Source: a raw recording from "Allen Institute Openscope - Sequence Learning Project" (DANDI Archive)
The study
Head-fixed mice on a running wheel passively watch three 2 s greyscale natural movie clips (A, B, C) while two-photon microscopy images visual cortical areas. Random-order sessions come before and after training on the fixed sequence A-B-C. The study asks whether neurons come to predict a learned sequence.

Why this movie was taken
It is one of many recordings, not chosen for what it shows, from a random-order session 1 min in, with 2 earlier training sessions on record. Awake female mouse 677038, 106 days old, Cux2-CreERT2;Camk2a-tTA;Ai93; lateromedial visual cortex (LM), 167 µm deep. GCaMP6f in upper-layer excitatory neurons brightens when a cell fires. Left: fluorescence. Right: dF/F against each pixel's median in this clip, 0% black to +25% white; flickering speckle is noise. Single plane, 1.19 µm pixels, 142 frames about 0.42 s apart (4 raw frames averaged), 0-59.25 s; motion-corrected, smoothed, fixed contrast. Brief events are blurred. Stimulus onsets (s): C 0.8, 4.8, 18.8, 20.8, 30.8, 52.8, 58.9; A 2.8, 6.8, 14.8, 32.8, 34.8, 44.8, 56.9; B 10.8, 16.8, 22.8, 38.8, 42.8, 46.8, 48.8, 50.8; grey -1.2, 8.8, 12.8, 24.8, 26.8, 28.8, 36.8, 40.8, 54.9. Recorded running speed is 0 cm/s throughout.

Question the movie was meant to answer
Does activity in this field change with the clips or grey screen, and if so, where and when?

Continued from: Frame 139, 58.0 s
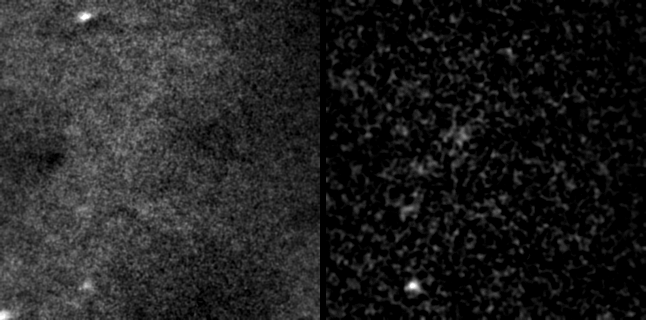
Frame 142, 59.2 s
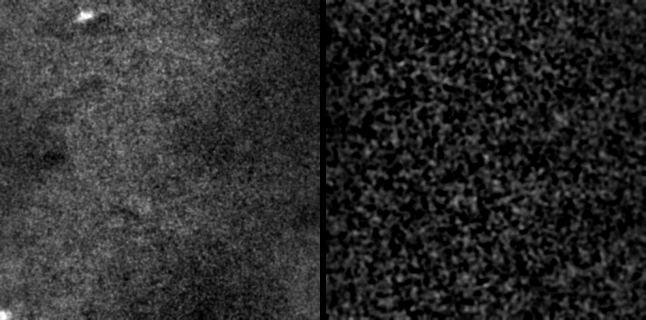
LM hands its late-A activity to a different pair of neurons, then goes quiet as C begins. By 58.4 s, 1.5 s into A, the lower-left cell is nearly gone, while a neuron up and right of the dark patch and a fainter spot to the patch's right brighten modestly against a dark field. The first sits where a cell fired late in the fifth B, so late-clip drive not tied to one clip is possible. The second is about 15 µm from the cell that fired late in A and B, so it is probably a neighbour. Both have faded by 58.8 s, and no soma stands out at 59.2 s, 0.3 s into C.

Diffuse dF/F falls to 4% below median late in A, begins to recover at 58.8 s, in a frame that probably spans C's onset, and rises further in C, as in earlier trials.

Across the recording, somatic transients are several times rarer in grey than in clips. Most cells fire on only some trials, but a few return at a fixed moment of one clip: the central neuron about 1 s into five of seven A clips, an upper-left one early in three B clips, and an upper one 0.7-1.1 s into three C clips. The field-wide signal repeats with each clip and is probably mostly screen light.

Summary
LM's upper-layer neurons combine input relayed from primary visual cortex with local and top-down signals, and GCaMP6f reports their spiking as rises that outlast it. In this still, awake mouse a few scattered somata fire briefly, then others take over. Some return at a fixed moment of one clip. A central neuron fires 0.8-1.4 s into five of seven A clips (3.8, 8.0, 16.0, 34.0, 45.8 s); it or a close neighbour also fires in two C clips (19.8, 21.9 s). An upper neuron fires 0.7-1.1 s into three of six C clips (1.7, 19.8, 31.5 s), and an upper-left one 0.3-0.5 s into three late B clips (43.3 weakly, 47.1, 49.2 s). A neuron right of the dark patch fires late in three B clips and one A. The persistently bright neuron rises as the first C begins (0.8 s) and in grey (37.8, 41.2-41.6 s). Diffuse dF/F follows each clip, high through mid-B, low late in A, and nearly flat in most grey periods.

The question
Yes. Somatic transients of at least 10% appear about 0.2 times per frame in grey and 0.6-1.0 times in the clips, after the first 0.4 s of each. They come from scattered neurons rather than one region. The clearest clip-linked cells are the central one midway through A, the upper one in C and the upper-left one at B's opening; all miss trials. Grey holds long quiet stretches but also bursts (9.7, 37.8-38.2 s), so images are not required for firing. The whole field also changes with the clips: its course repeats so closely that other trials of the same clip predict about 70% of its variance. Because the swing is nearly equal over dark and bright tissue, it is probably mostly stray screen light and should not be read as population activity. Few trials, and cells picked out after seeing the data, keep selectivity provisional. Learning or prediction cannot be judged from this session alone.

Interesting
The repeating cells skip many trials yet keep their timing. In V1, movie responses have been described as episodes stable in time but unstable in gain across weeks (PMC8397750), and LM may share this. In the same mouse's matching field ten days later, the upper-left position again fires early in most B clips and the central one again tends to fire in A. I am fairly confident in both; hundreds of trials with registered traces would settle their selectivity.

Fine tissue contrast is about 6% lower in grey than in clips, although the field's mean is similar. A quieter mesh of dendrites and axons could explain this, with slow focus or blood-volume changes as alternatives. Confidence is low. A shielded objective, an activity-independent red marker and z-stack registration would separate neuropil, light leak and movement.

The persistently bright upper neuron still shows transients, so its calcium signal is not saturated, and two of its three clear rises came in grey. High GCaMP expression or raised resting calcium could explain its brightness; I am moderately confident that it remains active. Lifetime imaging with a suited indicator, targeted recording and later histology could test its calcium, firing and health.

